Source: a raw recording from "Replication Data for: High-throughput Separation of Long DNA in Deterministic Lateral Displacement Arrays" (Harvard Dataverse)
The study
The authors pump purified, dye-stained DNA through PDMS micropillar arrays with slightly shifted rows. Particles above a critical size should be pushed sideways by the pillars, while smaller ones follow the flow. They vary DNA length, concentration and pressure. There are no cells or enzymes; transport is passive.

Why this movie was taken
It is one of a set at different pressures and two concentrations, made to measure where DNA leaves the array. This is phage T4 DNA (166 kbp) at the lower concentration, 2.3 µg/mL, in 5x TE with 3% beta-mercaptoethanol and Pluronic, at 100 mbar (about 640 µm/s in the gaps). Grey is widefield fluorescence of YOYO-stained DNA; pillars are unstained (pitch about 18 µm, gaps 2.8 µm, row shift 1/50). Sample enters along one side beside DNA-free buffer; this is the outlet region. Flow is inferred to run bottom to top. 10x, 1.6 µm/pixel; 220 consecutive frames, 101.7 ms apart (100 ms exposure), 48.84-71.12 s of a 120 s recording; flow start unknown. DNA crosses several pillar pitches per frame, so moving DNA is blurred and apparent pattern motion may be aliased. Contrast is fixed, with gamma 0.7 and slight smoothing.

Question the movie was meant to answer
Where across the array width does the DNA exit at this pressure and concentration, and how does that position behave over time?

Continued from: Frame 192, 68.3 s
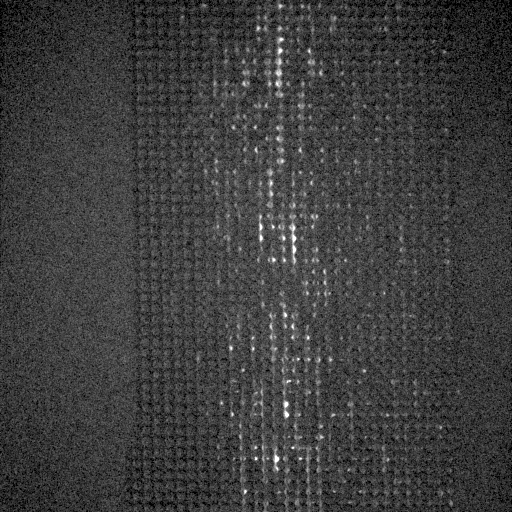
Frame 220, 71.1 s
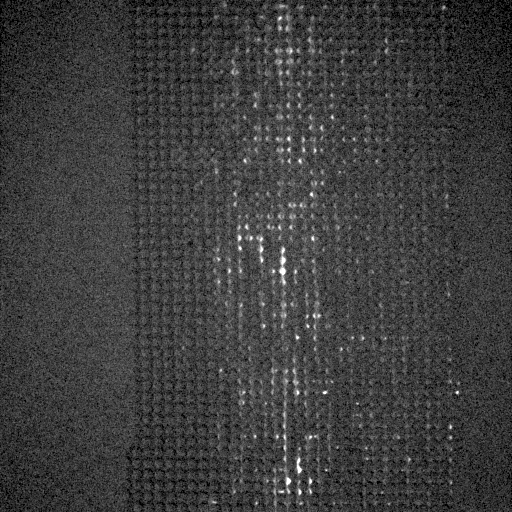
The T4 DNA still leaves in pulses through the central channels, so the exit position has held for the whole 22 s. The two level streaks three channels apart stay level and reach the outlet region by 68.8 s at roughly 600 µm/s. Matched by channel and order, two bright objects behind them quicken from about 320 to 500 µm/s or more, while their lag grows slightly.

Three bright objects then enter two channels apart in a slanted line. From 70.6 to 71.1 s the leading one averages about 270 µm/s, the middle 370 and the rearmost 450, so their spacing shrinks from about 3.5 rows to little more than one. Unequal local paths can therefore compress a pulse as well as disperse it.

Beside the wall bordering the weaker population, spots linger from 70.6 to 71.1 s, shifting between the two sides of the same outermost pillar that DNA crept round at 57.5–58.5 s. That pillar evidently delays DNA repeatedly.

Over the whole recording, strands lying between channels of the weaker population tend to follow DNA in the channel nearer the empty wall and precede DNA in the channel nearer their own wall. Some of this DNA therefore probably switches channels against the tilt, whereas central DNA mostly stays in lane. Bumping in the central band remains compatible but unproven: the view spans less than one 50-row period, and the inlet position is unseen.

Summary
Pressure drives stained T4 DNA through the pillar array. Each molecule is a coil about as wide as a gap, which flow can deform, drape over pillars or carry within a clump. From 48.8 to 71.1 s the DNA leaves mainly through the central channels, with a weaker population toward one wall and almost none beside the other. Delivery is pulsed: compact streaks at 52–55 s, a more diffuse sheet at 55.8 s, then further pulses from about 57 s to the end.

Most followed bright streaks travel at 300–600 µm/s, while slower DNA makes 100–250 µm/s. I estimate the fluid's average over a full pitch at about 225 µm/s, so the streaks ride near mid-channel and much of the slower DNA needs no special hold. Fast DNA overtakes slow without visible blockage (54.4–54.7 s). Unequal speeds split some groups (52.8–53.7, 58.5 s) and compress others (70.6–71.1 s). DNA creeps round one wall-side pillar for about a second before rejoining the stream (57.5–58.5 s), and a compact clump creeps to the outlet (61.9–65.9 s).

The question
The movie answers the position clearly for these 22 s, but the sorting mechanism only partly. Most DNA exits in a central band. Its peak and median lie about 45% of the array width from the nearly empty wall, and about 63% of the outlet signal falls between 35 and 60%, with a weak tail reaching the opposite wall. Brightness fluctuates as pulses pass, but the median stays within 44–48% in every two-second block. In sibling recordings the median is similar at 50 mbar (about 44%) but lies further from the empty wall at 500 mbar (about 55%), as weaker displacement would give if the sample enters on the tail side.

The central band keeps to its lanes across the view, and the longest track (42 rows, 61.9–65.9 s) shifts 0.8 pitch toward the nearly empty wall, as bumping predicts. This is not proof: tracks are shorter than one 50-row period, mostly follow bright objects, and lack a visible inlet. Near the walls, which slant with the pillars, the fluid may itself follow the tilt. In the weaker population some DNA probably switches channels against the tilt in the upstream rows, so that part does not behave as purely bumped.

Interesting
1. Bright objects repeatedly enter through the same few central channels (55.8, 61.9, 71.1 s). An upstream trap may be releasing clumps, or bumping may line them up in shared lanes. The repetition is clear; its cause is a guess. Imaging the inlet and upstream array, and filtering the sample, would test it.

2. DNA repeatedly lingers at one outermost pillar beside the weaker population (57.5–59.9, 70.6–71.1 s), once leaving as a string about 50 µm long. In other arrays, disturbed flow at uncorrected walls stops some particles from either bumping or zigzagging (PMC11506467), which may apply here. The repeated site is clear; its cause, and whether one molecule was stretched, are guesses. Faster, higher-magnification imaging of sparse DNA with tracer beads would test both.

3. Strands lying between channels are longer-lived in the upstream quarter of the view, where the wall also steps back by about a channel. Further downstream they are brief. The step may drive local sideways flow that carries DNA across. The pattern is measured; the cause is a guess. Mapping beads around several wall steps would test it.

4. A compact clump stays slow while faint streaks run past it in an adjacent channel (61.9–65.9 s). Pillar friction or a position near the floor or ceiling could explain it. Its slowness is clear; the cause is not. Depth-resolved tracking alongside inert beads, with varied Pluronic coating, would separate these.

